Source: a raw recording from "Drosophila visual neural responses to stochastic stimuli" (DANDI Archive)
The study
The authors image neurons of the motion-detection circuit in the optic lobe of living Drosophila while the flies view visual stimuli. They alter ion channel expression in single cell types to ask how the timing of excitatory and inhibitory inputs relates to the speed tuning of motion detection.

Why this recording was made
It is one of many, from a control female with no manipulation listed; other flies in the set carry RNAi against the calcium channel cacophony in CT1. Two-photon imaging (930 nm) of lobula terminals of the inhibitory amacrine cell CT1, with GCaMP6f (brighter when calcium rises). One grey fluorescence panel; no structure is labelled. The clip is an excerpt (raw frames 5431-6210 of 11577), 0 to 59.69 s, 195 frames, about 0.31 s apart at the stated 13 Hz (the series header says 3 Hz, taken to be an error). Four raw frames are averaged into each, with 1 px smoothing, so fast changes are blurred. Contrast is fixed; bleaching is not corrected. Stored frames appear already motion-corrected, which can leave black margins and jumps. Stripes or uniform flicker are probably stray stimulus light. What stimulus was shown, and when, is not stored; scale is not recorded; orientation may be rotated or mirrored. The clip was not chosen for its content and may be uneventful.

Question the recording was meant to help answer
How does calcium in CT1's lobula terminals behave over time in control flies during a visual-stimulus session?

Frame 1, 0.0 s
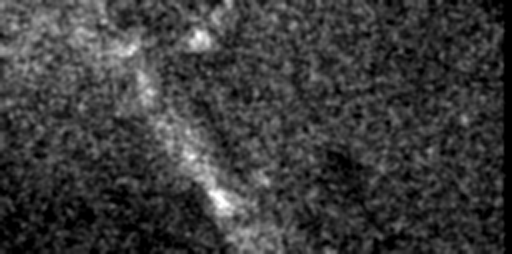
CT1 is a single wide-field amacrine cell in each optic lobe. From other work, it is GABAergic and sends a terminal into nearly every column of medulla layer 10 and lobula layer 1. Thin neurites link these terminals but isolate them electrically, so each acts largely as a local unit. In the lobula, the terminals receive OFF-pathway input, chiefly from Tm1 and Tm9, and inhibit T5 dendrites, the first direction-selective stage for moving dark edges. Darkening should depolarise a terminal and open voltage-gated calcium channels, including cacophony. The calcium that enters promotes GABA release and brightens GCaMP6f. Because cacophony knockdown in CT1 is the test in other flies, this control asks how terminal calcium normally behaves during visual stimulation.

Here the terminals show weak, uneven GCaMP6f signal along a slanting band, probably lobula layer 1 cut in cross-section. Brighter clumps within it are probably single terminals or small groups, with one especially bright toward one end. A separate bright patch beside the band and a diffuse haze at its other end may be more CT1 neurite or out-of-focus neuropil. The surrounding tissue is little above noise. One frame cannot separate high calcium from more indicator or a thicker process, so whether any terminal is active remains open.

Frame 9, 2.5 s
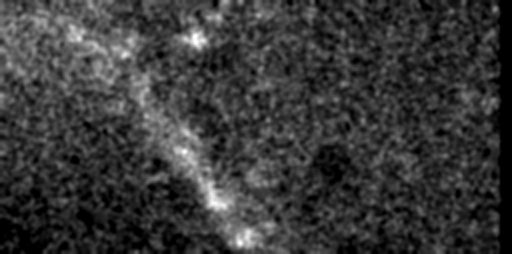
CT1's lobula terminals show no band-wide calcium rise over these 2.5 s, but the stretch of band just toward the hazy end from the mid-band dims slightly. From 1.8 s its GCaMP6f signal lies about 15% lower above tissue background than in the first 1.5 s. The brightest group, the mid-band and the separate patch vary little more than photon noise allows. CT1's lobula terminals are known to lower their calcium when light increases over their column (PMC8371135), so a local fall is possible, though so small a change could also be noise or a slight focus change. The lasting unevenness along the band probably reflects baseline fluorescence: more indicator, thicker processes or sustained resting calcium.

The group just beyond the brightest terminals looks more compact and brighter at 2.5 s than at the start. Because its neighbours do not brighten with it, a local calcium rise would suit CT1's electrically isolated terminals. But the signal had already varied in between, and one frame does not establish a response.

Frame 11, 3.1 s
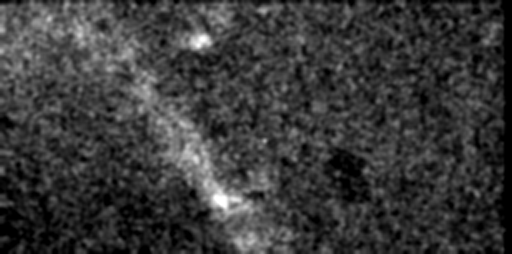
CT1's lobula terminals show no calcium rise that stands out at 3.1 s. The brightest group looks sharper and more compact than at 2.8 s, but its total signal is no higher than during the first 1.5 s, so the light has gathered into a smaller shape without the group gaining any. A calcium entry should add fluorescence to the terminal it fills. Photon noise, which is large in frames this dim, can redraw a terminal in this way. A very local entry into part of the group cannot be excluded.

The neighbouring group that looked compact at 2.5 s is dimmer and more diffuse by 3.1 s. That is fast enough for a GCaMP6f transient to decay, yet a bright single frame followed by average ones is also what noise produces. The tissue shifts by much less than the width of a terminal group. The stretch toward the hazy end stays dimmer than at the start, so its small fall, if it is calcium, outlasts a brief transient.

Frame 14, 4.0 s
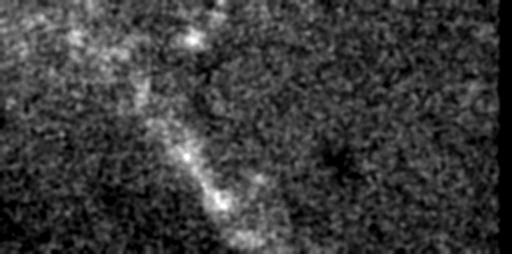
CT1's brightest terminal group changes outline between 3.1 and 4.0 s without a measurable calcium transient. It spreads at 3.4 s, is broken up at 3.7 s and is less compact at 4.0 s, but its total signal moves up and down within photon noise. Calcium clearance after a brief entry would lower the signal once, over several tenths of a second, and the group does not follow that course. The side spot beside it stays visible at 4.0 s, so it is probably a standing process.

The stretch just toward the hazy end from the mid-band remains about 14% below its level in the first 1.5 s, and the next terminal group into the haze is also lower. A small, lasting fall in calcium there would suit less OFF input or more light over those columns, although a slow focus change could look the same. The separate patch keeps its brightness, with a thin, beaded extension beside it that supports its being part of a neurite, probably CT1's. A mid-band spot sharpens only at 4.0 s, too briefly to call active.

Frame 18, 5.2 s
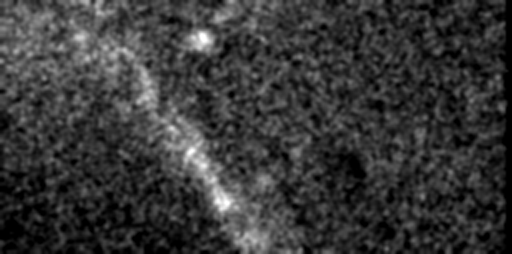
CT1's terminals near the hazy end regain their earlier signal, while the rest of the band shows no convincing calcium change. The stretch next to the mid-band, dimmer since 1.8 s, is back near its usual level at 4.9 s, and at 5.2 s it appears as a narrow strand that almost joins the mid-band terminals. A dip of about 3 s followed by recovery in place could be a small, local calcium fall, as CT1 is known to show when light increases (PMC8371135). It is only about 14% of the signal above background, though, and a slow focus change could produce it. The strand's sharp outline at 5.2 s rests on one noisy frame.

The brightest group and the mid-band keep about the same brightness, with changes in outline but no clear rise and decay. The mid-band spot that looked brief at 4.0 s stays recognisable through 5.2 s, so it is probably a standing terminal or thick process. The small spot beside the brightest group also persists at 4.0 and 4.6 s, as a standing side process would.

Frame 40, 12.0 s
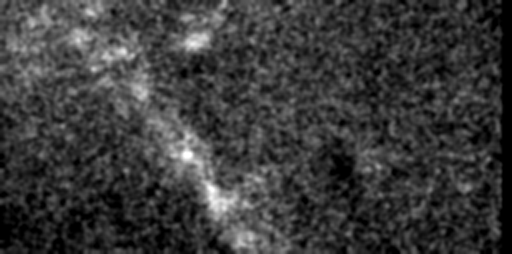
CT1's mid-band terminals slowly gain fluorescence through 12.0 s, without any brief or band-wide response. Averaged over a few seconds, their signal above tissue background is about 10% higher at 8.5-12 s than at 2-5 s, and the neighbouring stretch toward the hazy end has risen by a similar amount as its earlier dip recovers. The brightest group gains only about 4%, while the separate patch and the background hold steady, so a general gain in signal is unlikely. A small rise in resting calcium across several columns would fit, but so would a slow tilt of the tissue, and this recording cannot separate them.

On top of this the mid-band redraws itself from frame to frame: compact at 8.6 s, broad at 9.8 s, looped at 11.7 s and one sharp spot at 12.0 s. These changes are about as large as photon noise, so the spot does not establish a local entry. The spot beside the brightest group is present throughout, and by 12.0 s faint signal almost joins the two, so it is probably a standing side process.

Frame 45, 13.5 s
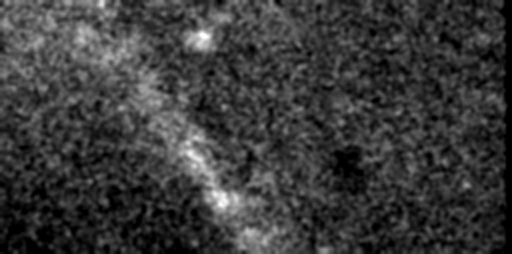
CT1's lobula terminals still show no shared calcium rise, and the mid-band spot gives little support for a local response. From 12.0 s it is less distinct at 12.3 s and part of an elongated streak by 12.6 s. Signal then broadens there at 12.9 s, sharpens to a smaller spot at 13.2 s and stretches out again at 13.5 s. A single calcium entry should rise once and then decay. This back-and-forth at one place better fits a standing terminal or thick process seen through photon noise, though repeated brief entries could be blurred into it.

The brightest group varies only within noise, so its calcium probably stays near baseline. Toward the hazy end, a small terminal group is distinct until 13.2 s and looks diffuse at 13.5 s. That single-frame drop is no larger than noise, so it shows neither calcium clearance nor a change of depth. The separate patch is compact again, as a standing structure would be.

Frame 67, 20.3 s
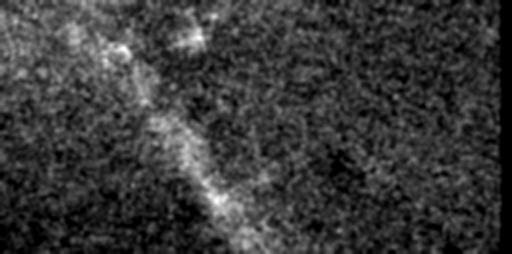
CT1's brightest terminal group loses signal late in this interval, while a group near the hazy end gains it. The brightest group holds its level until about 17 s, then declines by about 10% above tissue background, reaching its lowest level so far near 19.7 s. The group just beyond it moves the other way, recovering about 11% from a low near 14.5 s, and the mid-band total barely changes. Neighbours changing in opposite directions argue against common OFF input. Electrically isolated terminals could each follow their own column, with less OFF input or more light lowering calcium in one, though a slight tilt of the tissue could also do this.

Near the hazy end, one terminal group is brighter in most frames from 18.5 s and forms a curved arch at 20.3 s. A rise lasting about 2 s, about 9% on average, is more than a single noisy frame, so it is a fair candidate for local calcium entry; decay in place would strengthen it. The separate patch does not brighten with it, and its extension is clearest at 18.2 s, supporting its identity as a neurite.

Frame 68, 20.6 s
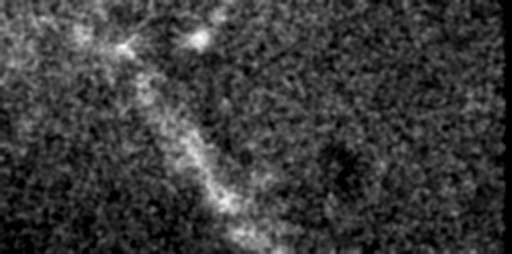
CT1's lobula terminals keep the pattern of the last 2 s: the group near the hazy end stays raised and the brightest group stays low. The hazy-end group holds its signal from 20.3 to 20.6 s, so there is no decay yet, although 0.3 s is short for GCaMP6f to fall. Its outline changes from a curved arch to a small spot with short, thin arms. In so dim a structure, photon noise can redraw the shape while the total stays the same, so the remodelling says little about calcium or depth.

The brightest group remains roughly 10% below its level of a few seconds ago. A decline lasting longer than a second is too slow for GCaMP6f decay after one brief entry, and would need a sustained fall in calcium or a slow focus change. The mid-band, the separate patch and the group beyond the brightest one do not change measurably in this step, so no shared response is under way.

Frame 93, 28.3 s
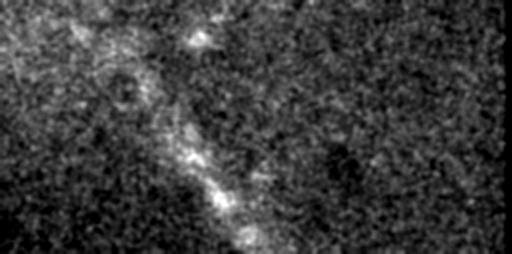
CT1's brightest terminals recover from their low near 20 s and climb gradually through this interval. By 26-28 s their signal above tissue background is about 17% higher than at 19-22 s. The mid-band spot nearest them gains about 10%, and sharpens at 27.1 and 28.3 s. The separate patch and the background stay flat, so this is not a uniform gain in signal. A slow calcium rise shared by a few adjacent columns would fit more OFF input or less inhibition from light there. It builds over several seconds, though, far more slowly than one brief calcium entry, and a slow tilt bringing that end of the band into focus remains possible. Decay in place would favour calcium.

The group near the hazy end that was raised at 20.3 s does decline. Its signal falls unevenly over the next 4 s and by 26-28 s is about 15% lower. A rise and fall in place is what a local calcium change predicts, but the size is modest for so noisy a terminal. The two ends of the band therefore change in opposite directions, as isolated terminals could.

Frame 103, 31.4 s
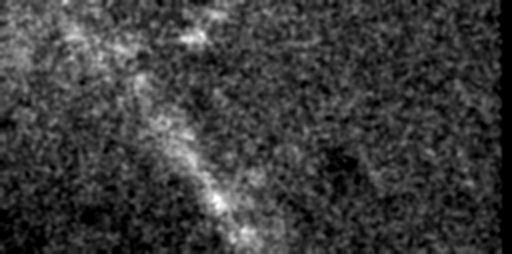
CT1's brightest terminals complete a slow rise and fall. Their signal peaks near 29.2 s, then drops from 30.5 s, and by 30-31.5 s is about 9% below the 26-28 s level. The mid-band loses about 8% over the same few seconds, most clearly at its spot nearest the brightest group, and that loss too is evident by 30.2 s. Two neighbouring groups declining together, while the separate patch and the background stay level, suit a small calcium rise and decay in adjacent columns better than a general loss of signal. A slight tilt of this part of the band remains possible, and without stimulus times nothing ties the change to visual input.

The group beyond the brightest one does not follow: it is bright at 28.3 s, near average at 28.6-28.9 s and bright again at 31.1-31.4 s. Toward the hazy end, the next stretch of band is drawn as a thin strand at 29.2 s, a narrow streak at 30.5 and 30.8 s and a small spot at 31.4 s. These single-frame shapes are within noise and give no sign of a response there.

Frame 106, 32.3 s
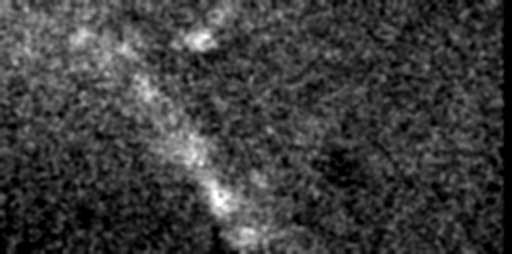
CT1's brightest terminals regain their signal by 32.3 s, rising about 10% above the level of the previous 1.5 s, so the decline before this was not lasting. The group beyond them is also bright, peaking at 32.0 s. Two adjacent groups brightening within a second could share a small calcium rise, but each change is close to the noise and the separate patch does not move with them. At 32.0 s the brightest group forks toward the small spot beside it, which supports that spot being a standing side process.

The mid-band keeps about the same total signal while its outline shifts, ending as a clump nearer the brightest group. The next terminal toward the hazy end, a small spot at 31.4 s, looks diffuse at 32.0 s and returns as a brighter streak, joined to the mid-band by faint signal. Photon noise is enough to redraw both, so neither a local input nor a new depth is needed. Calcium along most of the band probably stays near its baseline.

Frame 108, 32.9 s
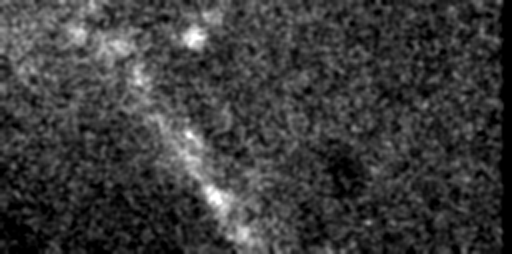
CT1's lobula terminals show no shared calcium rise over these 0.6 s; the band looks thinner and sharper rather than brighter. The mid-band group, a broad clump at 32.3 s, spreads into an elongated strip at 32.6 s and by 32.9 s resolves into narrow strands with one sharp spot. Clearing calcium should dim a terminal without slimming it, and the total mid-band signal hardly changes, so photon noise over a fixed set of terminals is the simplest reading. A brief local entry at the new spot cannot be excluded from a single appearance.

The brightest group is less sharply peaked at 32.6 s, where it extends toward the side process, then compact again at 32.9 s. Both changes are small, so its calcium probably stays near the level just before. Toward the hazy end, the terminal that returned as a streak persists as two close spots, without the clear decay a single calcium entry would predict, supporting a standing structure.

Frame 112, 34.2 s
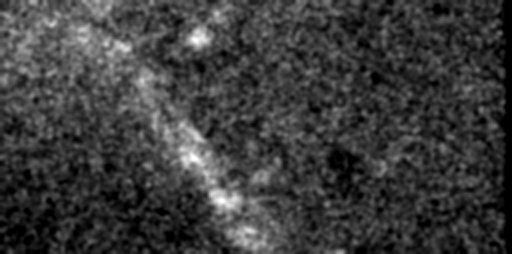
CT1's lobula terminals again show no shared calcium rise. The sharp mid-band spot left open at 32.9 s is gone by 33.2 s, replaced by a broader patch, so noise is likelier than a calcium entry, though a very brief one could fade that fast. A second mid-band spot, nearer the brightest group, emerges at 33.5 s and stays through 34.2 s. That persistence would suit a local, sustained calcium rise, but signal was already present there at 33.2 s, and a standing terminal at this place has been visible before.

The brightest group is high at 33.2 s, then falls, and over the last second averages about 8% less than at 31.6-32.4 s. The group beyond it declines too, while the mid-band does not. A small calcium fall confined to those columns would be possible in electrically isolated terminals, but the change is near the noise. The side process and the separate patch's extension are both clear at 33.8 s, as standing structures, and the hazy-end terminal's changing outline again stays within noise.

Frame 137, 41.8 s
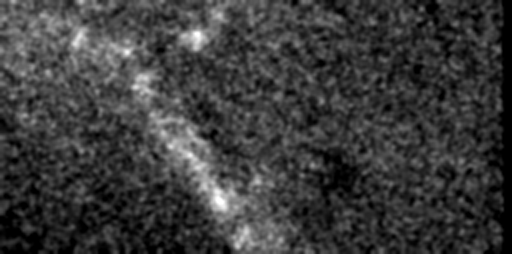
CT1's brightest terminals dip and recover in this interval, while the band as a whole shows no shared calcium rise. Their signal is low for about 2 s around 35.4 s, then regains about 7% and stays near its usual level through 41.8 s. Sideways movement during that dip is much smaller than the terminals and does not follow it, so a single shift does not explain it. A small, temporary fall in calcium is possible, as is a slow focus change. The group beyond also gains about 9% after the dip.

The mid-band spot near the brightest group does not behave like one sustained local entry. It merges into a smooth strip at 35.4 s, sharpens at 36.6 s, softens, and is a strip again at 41.8 s. On its hazy-end side another mid-band spot is brightest at 39.1 s, its highest so far, but only for a moment. Repeated weak OFF inputs could do this; standing terminals seen through photon noise are simpler. The patch's extension is continuous with it at 36.6 s, supporting a neurite. Responses shorter than a second could have been missed.

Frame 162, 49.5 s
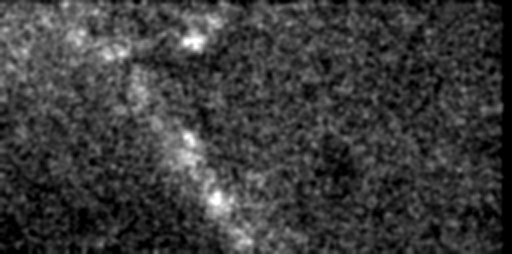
CT1's mid-band terminals dip briefly and then one of them brightens, without a shared rise along the band. Mid-band signal above tissue background falls by about 8% around 44-45 s and is restored at 45-47 s. More light over those columns could lower calcium in this way (PMC8371135), but the side process and the patch's extension dim at the same time, so a brief focus change is at least as likely. The hazy-end terminal concentrates into a spot at 45.5 s while its total signal stays average, so noise probably drew that spot.

A better local candidate comes last: the mid-band spot on the hazy-end side is bright at 48.0 and 49.2 s and reaches its highest level so far at 49.5 s. Meanwhile the brightest group and the one beyond it are about 6% and 13% lower than at 37-42 s. A local OFF-driven entry into one isolated terminal would fit, and decay in place would support it. At 45.5 s a thin line joins the brightest group to its side spot, further supporting a standing side process.

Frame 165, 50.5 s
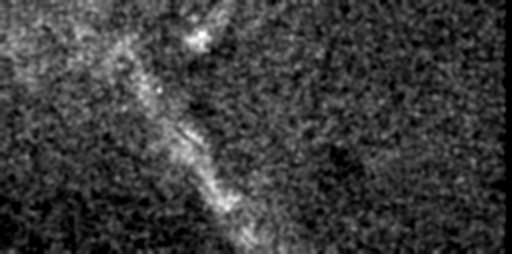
CT1's mid-band spot fades at once: from its peak at 49.5 s it is much weaker by 49.8 s and at its average level by 50.2 s. A drop within 0.3-0.6 s is fast enough for GCaMP6f after a very brief calcium entry, so a local response stays possible. But the spot turns into two patches, one peak and then parallel streaks with a narrow dark gap at 50.5 s, and photon noise adding to a standing terminal could look the same. The gap, seen once, may not be anatomical.

The band looks more continuous by 50.5 s, yet the stretch between the hazy-end terminal and the mid-band has not gained signal, so this is a change of outline and not a calcium rise. Common OFF input should brighten existing terminals in place, and none does so here. The brightest group loses its sharp peak and is low at 50.5 s, but one frame does not establish a fall. The separate patch stays bright as its extension sharpens into a streak, again suggesting a neurite.

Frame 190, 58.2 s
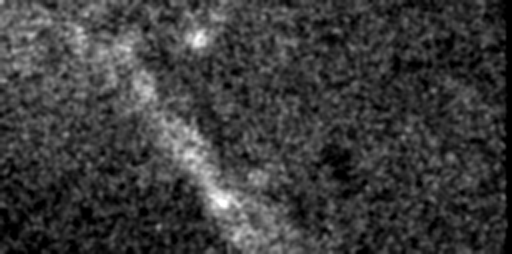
CT1's terminals dim together and then brighten across most of the band, the clearest shared change so far. At 51-54.6 s the brightest group, the group beyond it and the hazy-end terminals are all low, by roughly 4-10% against the preceding seconds. From about 55 s they climb, and at 55-58 s the brightest group is about 14%, the group beyond 22%, and the two hazy-end groups 12-14% above that trough. The mid-band gains about 5%. More OFF input to many columns after a lighter period would produce this in CT1's lobula terminals, and it would probably raise GABA release onto T5 there.

The cause remains open. Tissue background, the side process and the farthest group into the haze stay level, which argues against a general gain in signal. The separate patch also falls and recovers by about 13%, but it is lowest at 52.0 s and back by 54.5 s, while the brightest group is still low. A focus change could contribute, though not one moving all structures at once. The mid-band's narrow gap does not persist, and its sharp spots at 54.2 and 56.9 s stay within noise.

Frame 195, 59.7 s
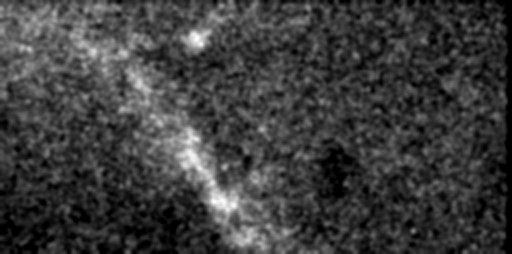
CT1's terminals end the excerpt at the highest band-wide level of the minute, continuing the rise that began near 55 s. The hazy-end terminals and the group beyond the brightest one peak at 58.5-58.8 s. The mid-band gains another 12% and is highest at 59.7 s, while the brightest group has levelled off. Compared with the trough at 51-54.6 s, these groups are now about 13-34% brighter above tissue background. The patch adds nothing in these last frames, and its extension, the side process and the background stay level, so neither better focus through the whole arbor nor a general gain accounts for it easily. A slow, shared calcium rise is therefore plausible, as OFF input to many columns could give, with the mid-band lagging. A gradual tilt of the band remains possible.

The rise has not finished, so no decay can be judged. At 59.1 s the hazy-end terminal dims while a mid-band spot peaks, and a brief local entry there remains possible. Without stimulus times, the change cannot be tied to what the fly saw.

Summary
CT1 is a wide-field GABAergic amacrine cell. From other work, its lobula terminals receive OFF input, mainly from Tm9 and Tm1 (PMC6338461), and inhibit T5 dendrites. Each terminal acts as a largely independent unit (PMC7069908). Darkening should raise terminal calcium column by column, while added light lowers it (PMC8371135).

Here the terminals, in a band that is probably lobula layer 1, kept the same uneven layout all minute, with small, slow changes on top. The brightest group fell about 10% by 20 s, climbed about 17% by 26-28 s, peaked near 29 s and fell again with the adjacent mid-band by 31 s; it dipped once more near 35 s. The mid-band gained about 10% over the first 10 s. Most of the band was low at 51-54.6 s and then rose together by about 13-34%, ending at its highest level. Single-frame spots and changes of outline were mostly no larger than photon noise. The best brief local candidate was a mid-band spot at 48-49.5 s.

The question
The movie answers the question partly. Terminal calcium shows no large, fast band-wide response, but it may not be flat: several groups drift by 10-20% over seconds, and the last 5 s bring a shared rise. The band-wide swing here is about 10%. Two other control recordings measured the same way swing by about 30-50%, and a third by about 13%, so this fly is at the weak end of a variable set.

The movie does not show what caused these changes. Background, side process and the farthest hazy group stay level during the final rise, which argues against a general gain in signal, but a slow tilt or focus drift cannot be excluded. Stimulus times are missing and subsecond signals may be lost in noise, so it gives no response timing to compare with cacophony knockdown.

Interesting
1. Most of the band dims at 51-54.6 s and brightens through 59.7 s, with the mid-band lagging. I think a shared calcium change is plausible, perhaps from OFF input after a lighter period, but I am not confident. Stimulus times, the recording beyond this clip and a calcium-insensitive red marker would test it.

2. The brightest group and the adjacent mid-band fall together after 29 s, while the hazy-end group near 20 s rises and falls out of step with them. This could reflect separate inputs to isolated terminals or slow tilt. Fast volumetric imaging with a red reference, with and without cacophony knockdown, could separate these.

3. Baseline signal differs persistently between terminals, and a bright patch with a beaded extension stands beside the band throughout. I am confident both are standing features, less sure whether the first reflects calcium, indicator or thickness, or whether the patch belongs to CT1. Lifetime imaging with a suitable calcium sensor and a z-stack with a membrane marker, compared with connectome reconstructions, would help.

